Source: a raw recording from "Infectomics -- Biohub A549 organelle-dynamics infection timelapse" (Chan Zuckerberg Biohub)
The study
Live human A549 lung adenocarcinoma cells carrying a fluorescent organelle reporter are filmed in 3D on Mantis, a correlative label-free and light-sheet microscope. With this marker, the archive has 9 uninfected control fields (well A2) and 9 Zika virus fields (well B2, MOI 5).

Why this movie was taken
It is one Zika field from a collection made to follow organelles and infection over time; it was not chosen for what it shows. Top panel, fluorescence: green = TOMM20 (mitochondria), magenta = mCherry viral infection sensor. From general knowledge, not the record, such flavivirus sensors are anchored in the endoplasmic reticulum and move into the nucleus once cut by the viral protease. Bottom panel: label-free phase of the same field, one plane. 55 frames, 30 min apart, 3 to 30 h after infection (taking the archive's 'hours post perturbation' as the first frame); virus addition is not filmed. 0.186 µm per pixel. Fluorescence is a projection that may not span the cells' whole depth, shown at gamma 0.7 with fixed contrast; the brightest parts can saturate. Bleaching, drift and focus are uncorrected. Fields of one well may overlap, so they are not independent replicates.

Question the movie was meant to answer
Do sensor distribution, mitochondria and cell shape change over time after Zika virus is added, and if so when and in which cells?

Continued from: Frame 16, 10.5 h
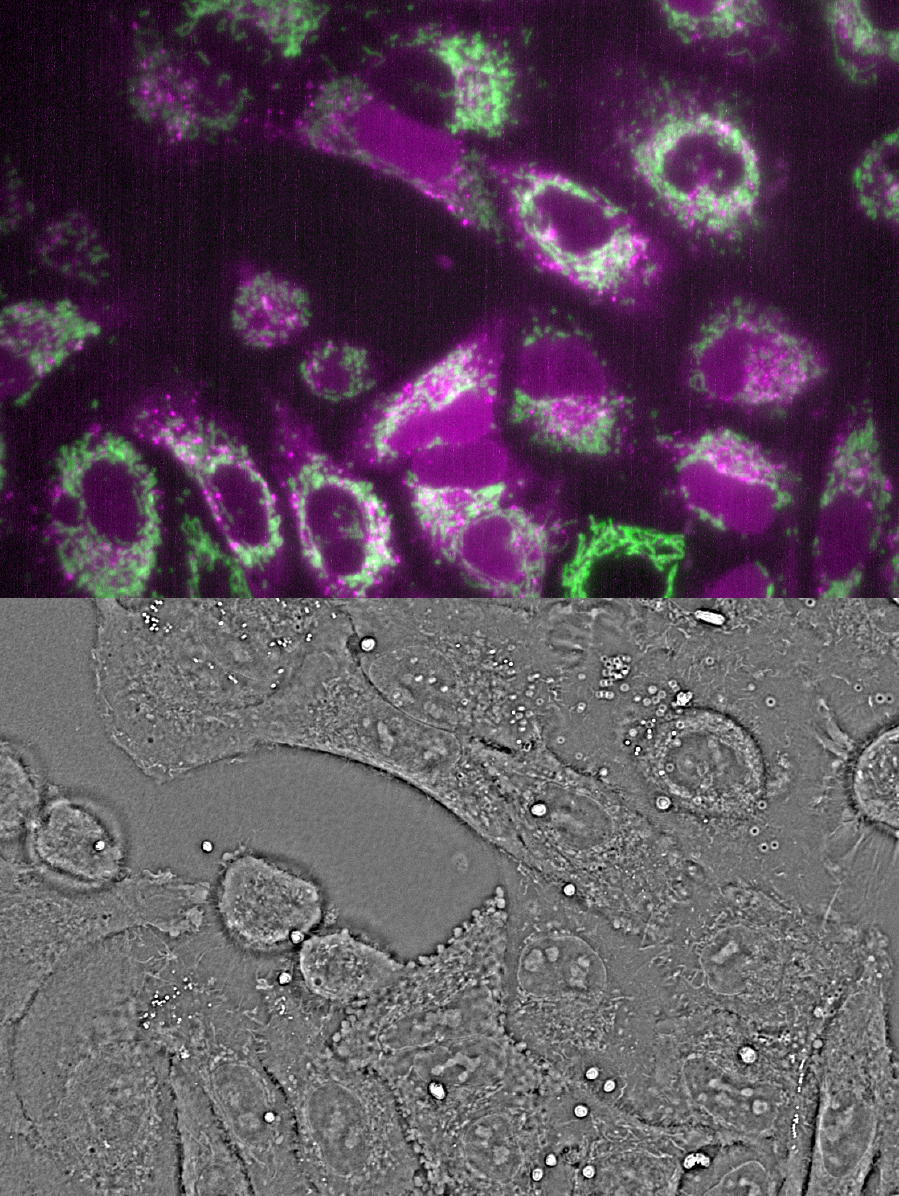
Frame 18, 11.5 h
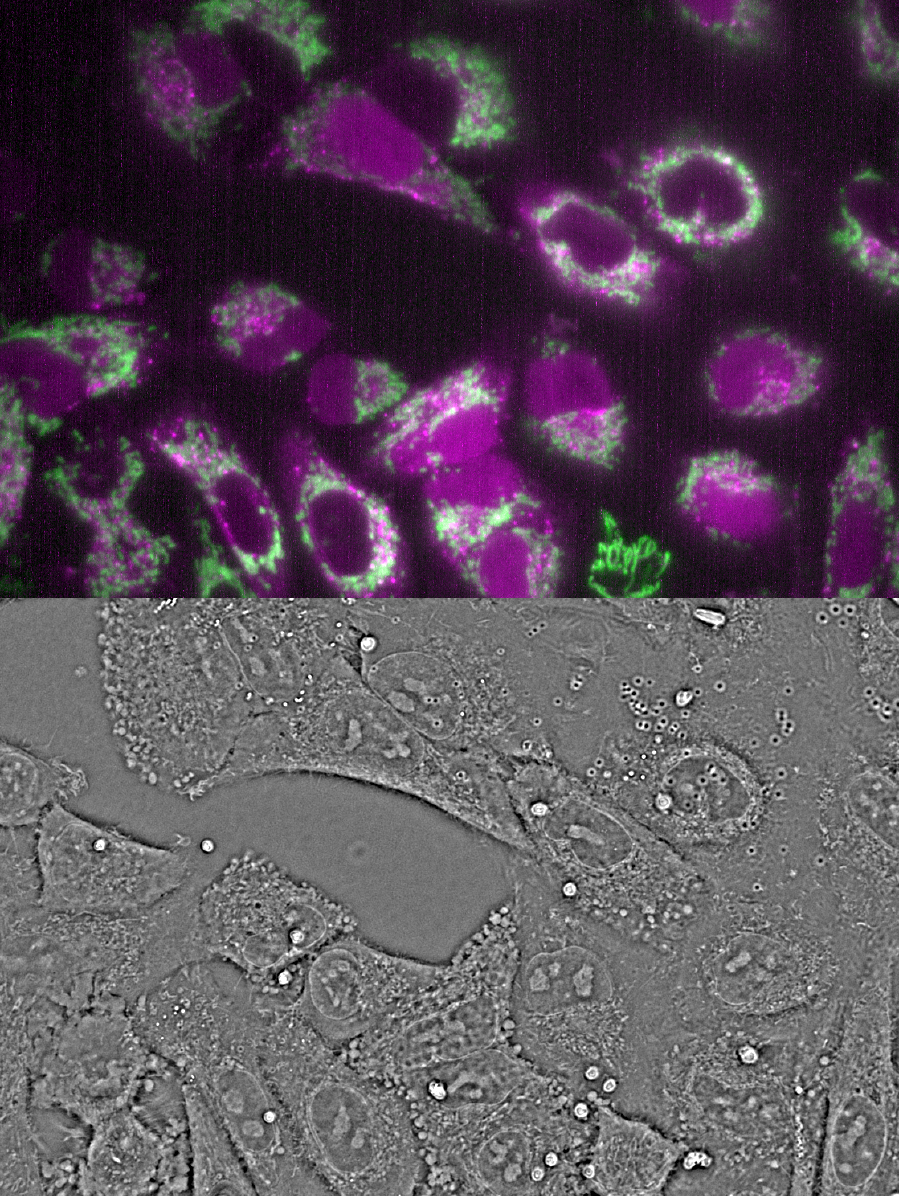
The dividing cells leave mitosis, and their re-formed nuclei hold a modest pool of sensor within an hour. Of the two daughters on the lower-left rim of the gap, the lower shows a nuclear outline by 11.0 h and the upper by 11.5 h, with mitochondria gathered on the other side. Their nuclear sensor is about 0.6 to 0.7 of the cytoplasmic level, only a little above daughters in uninfected fields, so mixing at mitosis can explain most of it. The pair at the far left also respreads, supporting division there.

The sensor-poor cell rounds at 11.0 h with short mitochondria, then spreads with threads by 11.5 h, probably as one daughter. The large lower-left cell loses its mitochondrial ring and becomes two blebbed bodies, most likely a division too.

In the two undivided cells right of the first daughters, the nuclei become more evenly sensor-filled, and the upper-rim nucleus keeps gaining to about 1.25 times its cytoplasm, whereas several neighbours keep dim nuclei. A division since filming began cannot explain these gains, and uninfected nuclei do not show them, so viral protease activity is now likely in these cells. The upper-left cell blebs again.

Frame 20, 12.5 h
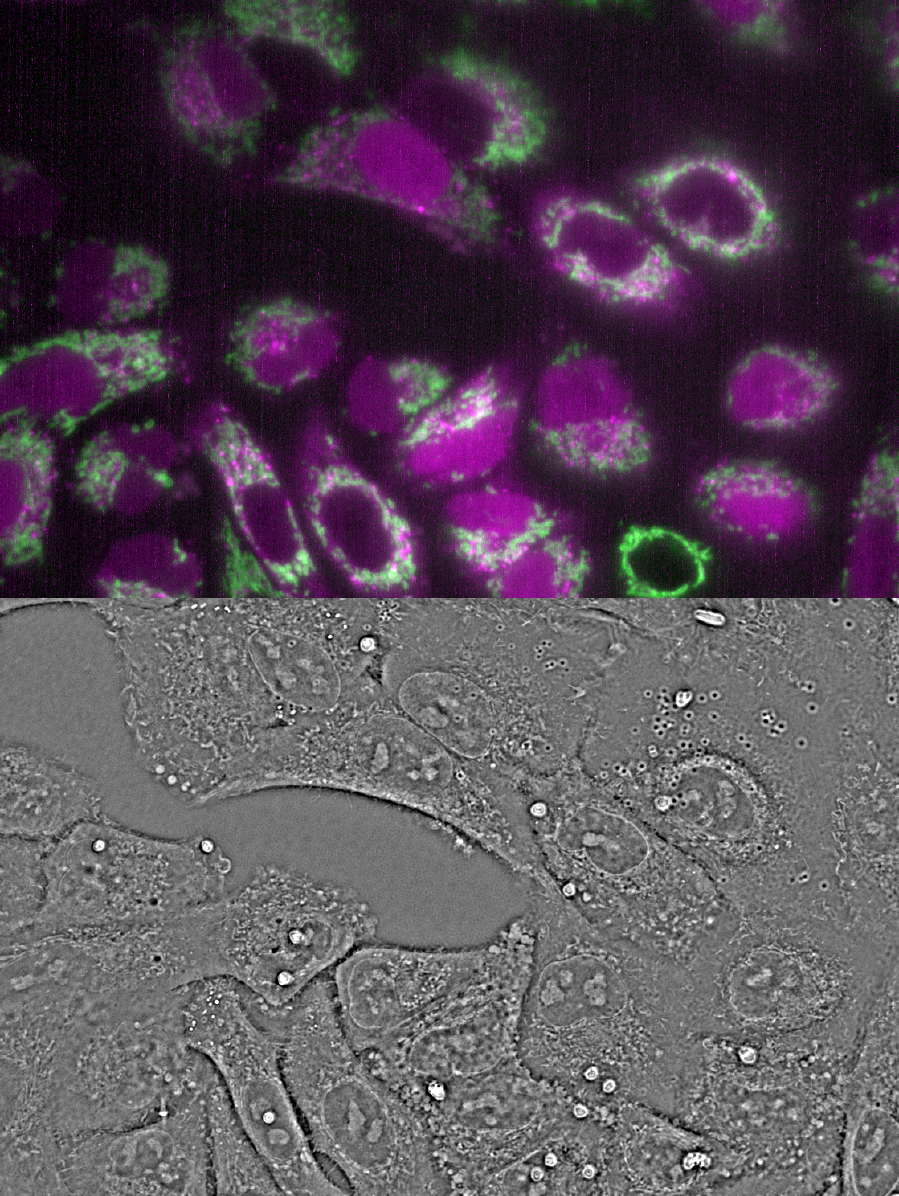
The lower-left division is now clear, because its two blebbed bodies become flattened daughters within an hour. By 12.0 h the lower has a distinct nuclear sensor pool, while the upper carries a small mitochondrial ring. By 12.5 h the upper's mitochondria sit largely on one side and its nucleus shows sensor too.

The first daughters reveal what follows division. Their nuclear sensor was about 0.4 of the cytoplasmic level at 6.5 h and has climbed to about 0.9, nine hours after they separated. A rise this slow does not fit simple trapping as the nuclear envelope re-forms; daughters in uninfected fields show no such climb over several hours. Continuing release from the ER, probably by viral protease, is the better explanation. The undivided upper-rim cell and the farther of the two cells right of the daughters now hold more sensor in nucleus than cytoplasm, while ring-enclosed nuclei stay dim.

The sensor-poor cell finishes respreading: its tangled mitochondrial threads wrap the nucleus by 12.0 h and tighten into a nearly closed ring by 12.5 h, so one-sided clustering is not universal after mitosis. Its nucleus stays dark, and it cannot report infection.

The upper-left cell loses most of its blebs again, while the elongated lower cell narrows and pulls from its neighbours, probably through reversible actomyosin contraction.

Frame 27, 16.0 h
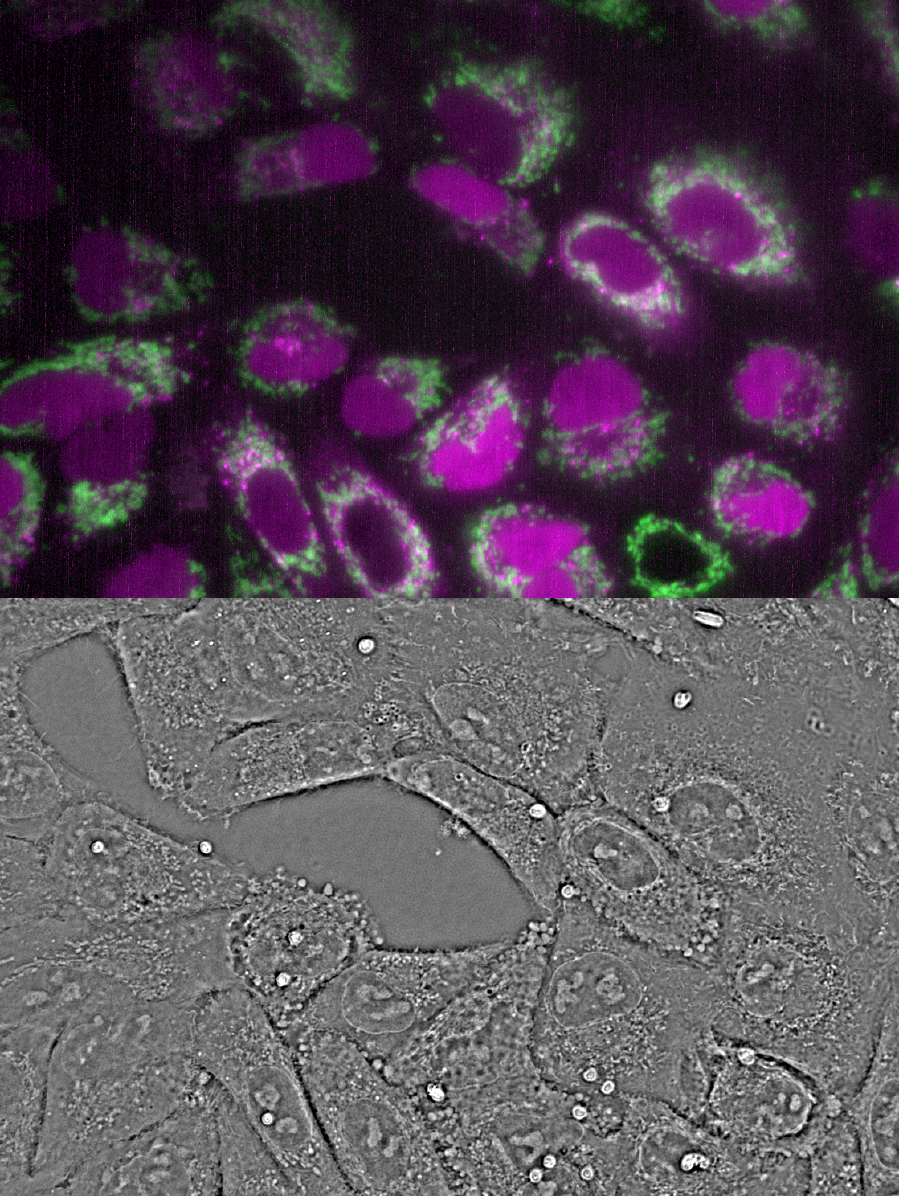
Sensor now moves into most nuclei, in divided and undivided cells alike. The upper-rim cell divides, showing that its nuclear sensor is largely soluble: at 14.0 h it narrows to a wedge and the nuclear pool disperses; by 15.0 h two blebbed daughters separate, and by 16.0 h both are flattened with nuclei brighter than their cytoplasm. It was nuclear-bright beforehand, so mitosis only redistributed sensor already freed.

The two cells with ring-shaped mitochondria at the right of the gap join in without dividing. Nuclear sensor climbs from about 0.4 of the cytoplasmic level at 12.5 h to about 0.7 in the smaller and 0.85 in the larger. The two undivided cells below them reach 1.4 and nearly 2. Protease cleavage is the likeliest common cause. The lower ring-bearing cell farther left only begins to rise, and its right neighbour stays dim, so timing differs between cells.

Below the nucleus of one of these undivided cells, a rounded cytoplasmic zone rimmed by mitochondria and sensor appears from about 13.0 h; it could be reorganised ER or a centrosome-Golgi region. The lower first daughter's nucleus also brightens, and its cytoplasm looks pitted in phase, possibly vacuolated. The lower-right cell contracts from 15.5 h. TOMM20 still marks threads in most cells, so mitochondria show no general collapse.

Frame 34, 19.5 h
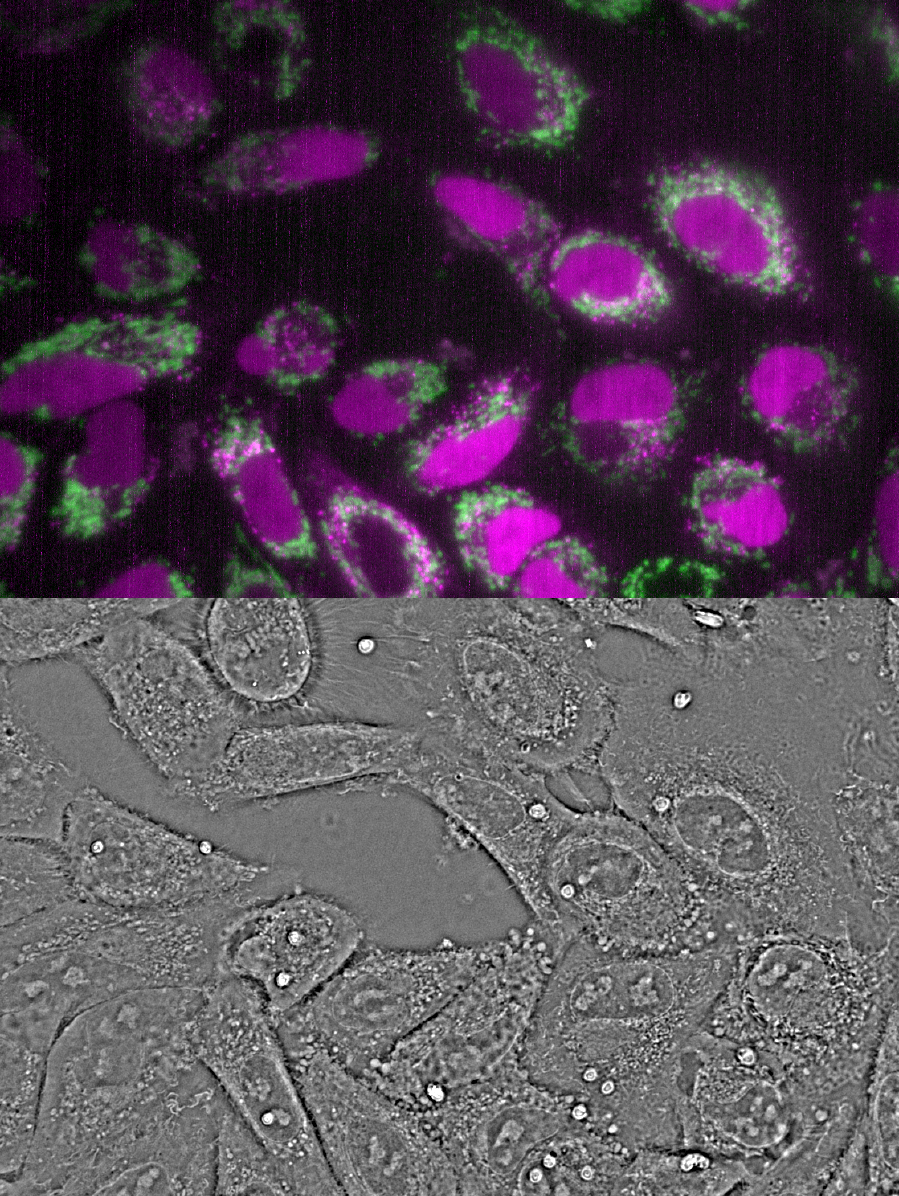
Nuclear sensor keeps rising in the two ring-bearing cells right of the gap, which strengthens the case for viral protease cleavage. Neither divides, yet both nuclei pass their cytoplasm, reaching about 1.05 and 1.15 times its level. Cytoplasmic sensor does not fall in step: in the smaller cell it stays roughly level over the mitochondria and becomes more punctate, so new sensor is probably made and cut as fast as old sensor leaves. Of the two lower ring-bearing cells, the left one's nucleus fills to about 0.9, whereas its right neighbour keeps a dim nucleus inside bright cytoplasmic sensor. This probably reflects unequal viral entry or translation.

A second change appears in nuclear-bright cells. The two undivided cells right of the first daughters and the lower-right cell develop a rounded, mitochondria-poor cytoplasmic zone against the nucleus, clearest from 17.0 to 19.5 h, and the nucleus is flattened or indented by it. In other work, Zika replication vesicles cluster on one side of the nucleus in A549 cells (PMC13288479), but nothing here labels them.

The contracted lower-right cell relaxes by 18.0 h without dividing, and the blebbed cell on the lower-left gap rim smooths its margin, so contraction remains reversible.

A second sensor-poor cell, beside the upper-left cell, rounds abruptly between 19.0 and 19.5 h, with retraction fibres and sparse, scattered mitochondria. Mitosis is likely.

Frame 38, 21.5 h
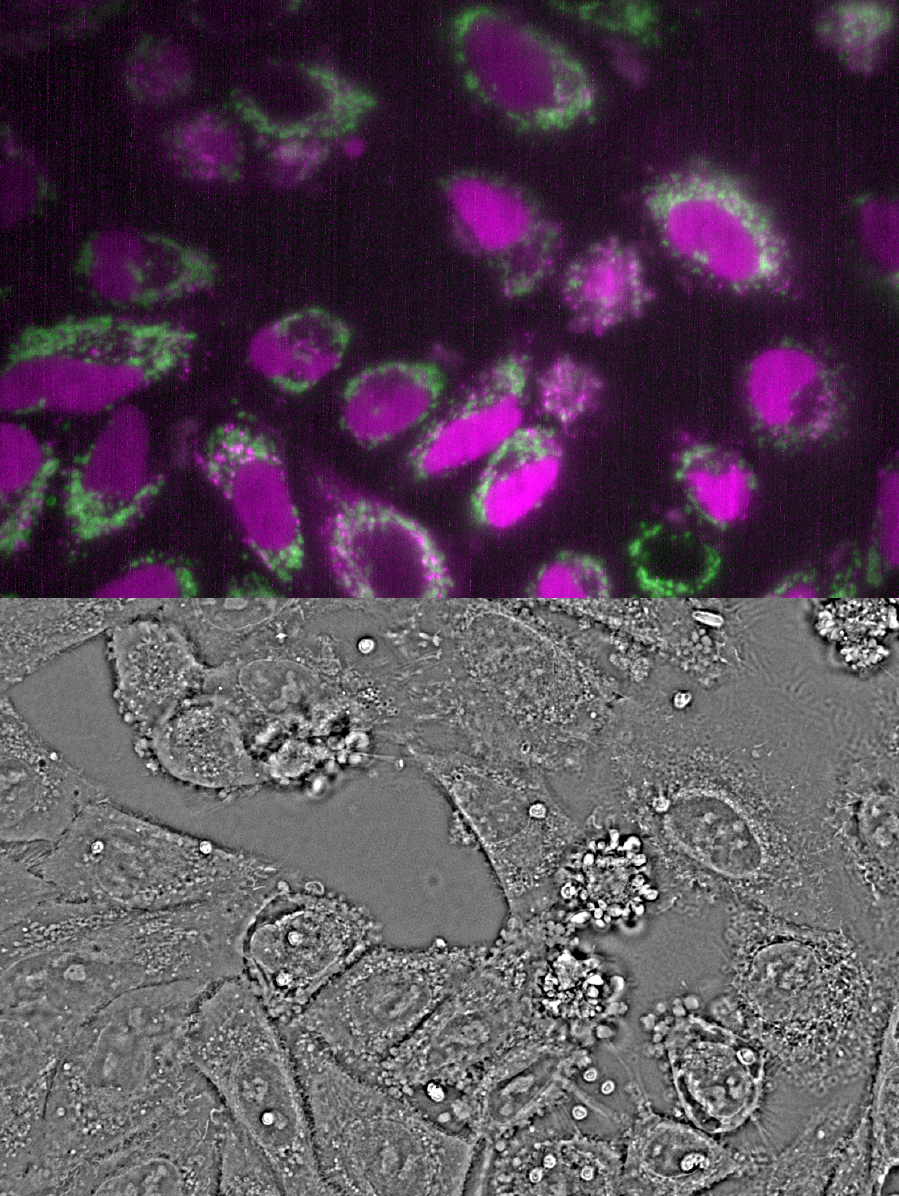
Cells right of the gap are now dying, a new phase that looks apoptotic. A spread, nuclear-bright cell collapses within 30 minutes, and by 20.0 h it is a shrunken cluster of blebs that has lost its nuclear sensor pool and left bare substrate. The smaller ring-bearing cell follows at 20.5 h; its sensor-filled nucleus loses its boundary and its TOMM20 ring breaks up. Another bleb cluster appears at the upper right edge from 20.0 h. None has respread by 21.5 h, unlike the earlier reversible blebbing. Sensor dimming probably reflects nuclear-envelope breakdown and leakage, though rounding out of focus may add.

Zika-triggered apoptosis is plausible because two of these nuclei had filled without division. Nuclear sensor does not fix the time of death, however: the larger ring-bearing neighbour stays intact. An upper-rim daughter becomes a bleb cluster by 21.5 h, and the lower-right cell contracts and blebs.

Division continues. The second sensor-poor cell is two bodies at 20.0 h and respreads with a still-dark nucleus, which confirms its mitosis. The upper-left cell rounds at 21.0 h and forms an apparent daughter pair by 21.5 h.

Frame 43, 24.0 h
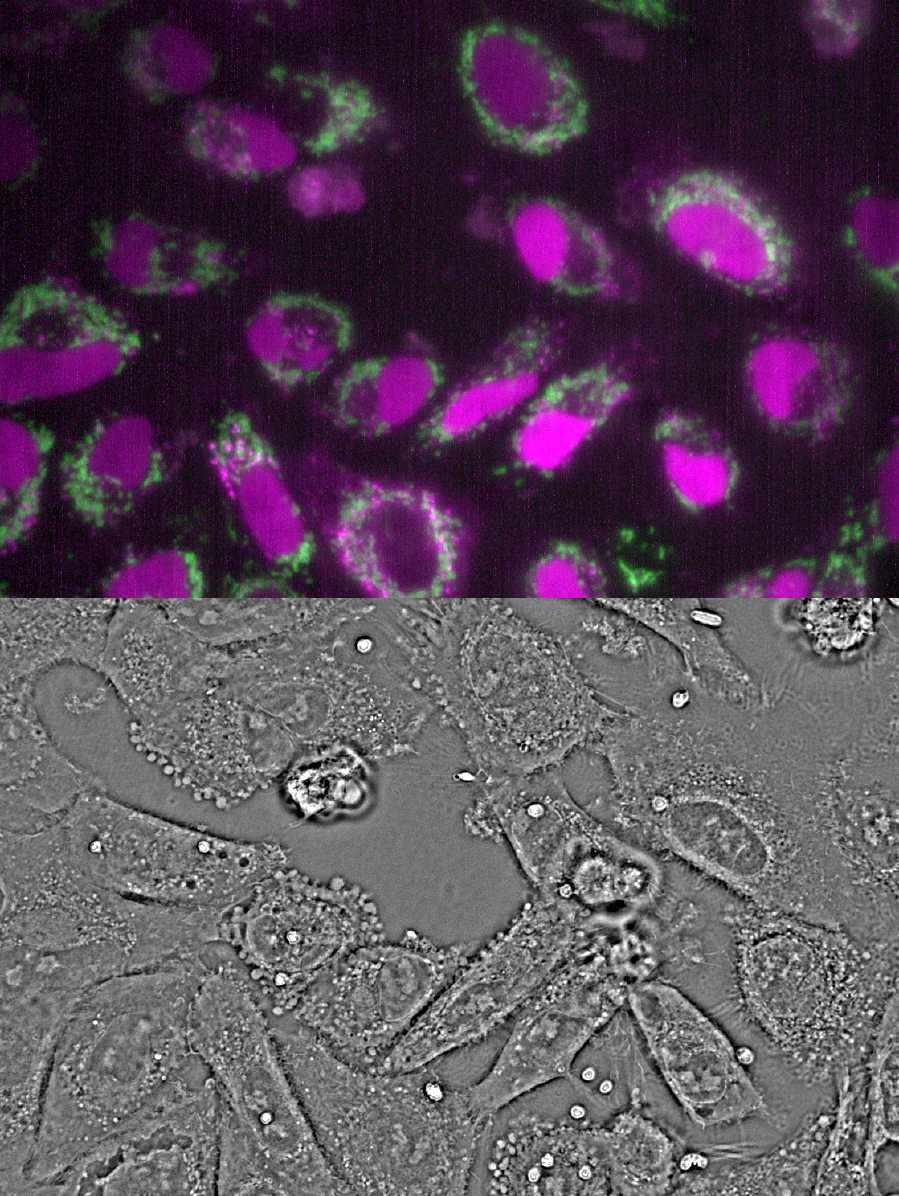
Three of the dying cells stay committed to death, but the lower-right cell recovers. The upper-rim daughter and the two collapsed cells right of the gap never respread; their fine blebs consolidate into compact, coarse-lobed bodies by 22.5 to 23.0 h. Sensor fades from the two right-hand bodies, probably through leakage or lifting from the substrate, while neighbours spread toward them. The lower-right cell, despite its sensor-bright nucleus, flattens and regains a smooth margin by 24.0 h, so contraction with nuclear sensor can still reverse.

The upper-left pair respreads with sensor-filled nuclei, confirming division. The sensor-poor cell at the lower edge loses its TOMM20 ring after 23.0 h, leaving clumps; mitosis, death and upward rounding remain possible.

More nuclear-bright cells now have the nucleus pushed to one side of, or indented by, a mitochondria-rimmed cytoplasmic zone; in one cell right of the first daughters it emerges during this interval. In other work, Zika replication vesicles in A549 cells gather asymmetrically at the microtubule-organising centre inside a microtubule cage (PMC13288479), which would suit this shape. An enlarged centrosome-Golgi region could look similar, although uninfected cells mostly fill this area with mitochondria. The lower ring-bearing cell still keeps a dim nucleus, so responses remain unequal.

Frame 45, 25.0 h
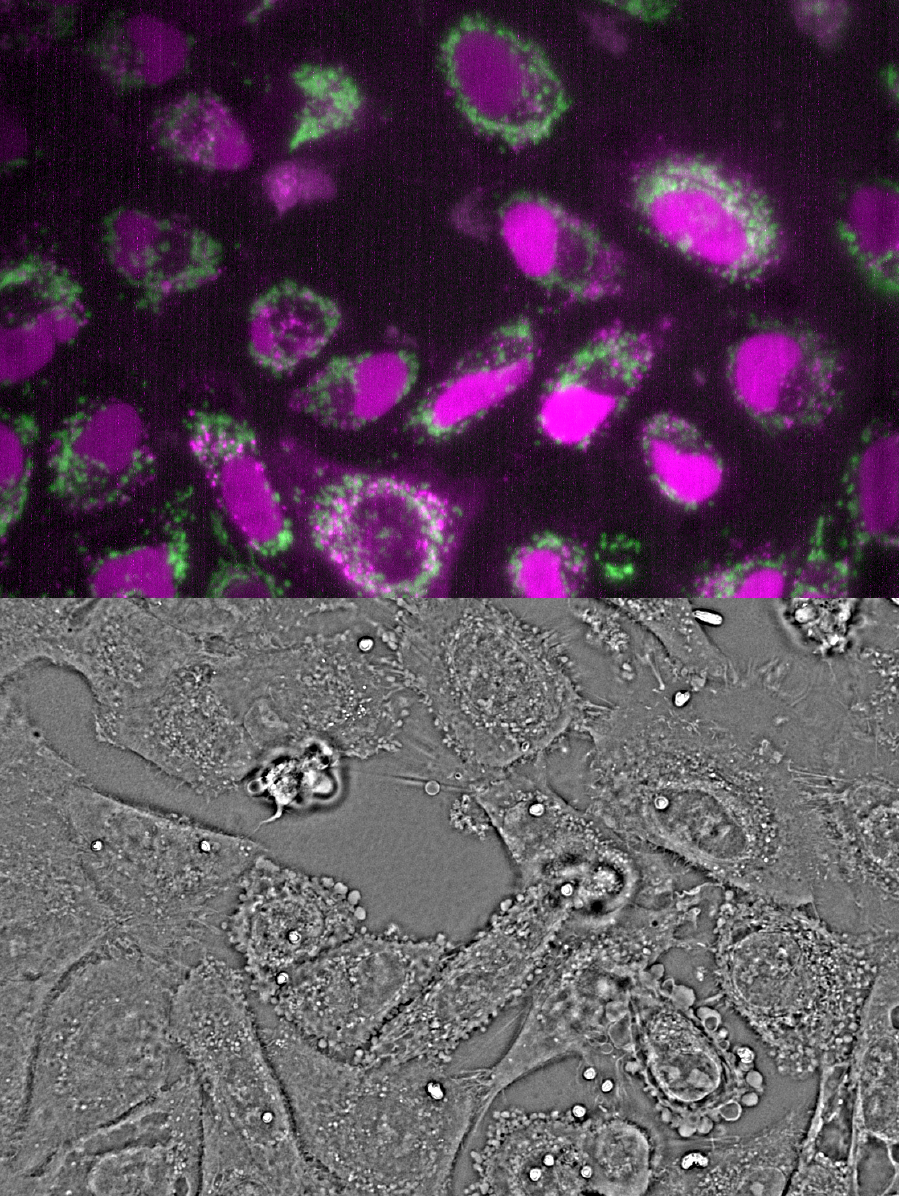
The lower-right cell contracts again, and this time its balloon-like blebs are larger than before. It is flat and smooth until 24.5 h, then by 25.0 h its corners have retracted and blebs ring it, probably because cortical tension tears membrane from weakened actin. Its nucleus keeps a sharp, sensor-filled outline, so it has not yet lost its nuclear contents as the dying neighbours did, and its fate is open.

The lower dead body right of the gap is gone from phase by 24.5 h, through detachment or clearance by neighbours, which now cover its site.

In the blebbed lower-left rim cell, TOMM20 and sensor tighten into a patchier cluster and its nuclear pool becomes less distinct, probably as it contracts upward. The sensor-poor cell's clumps persist without respreading, longer than the divisions seen here, favouring death or mitotic delay. The dim-nucleus ring cell gains granular-looking mitochondria and more cytoplasmic sensor puncta, perhaps ER reorganisation without detectable cleavage, though focus may contribute.

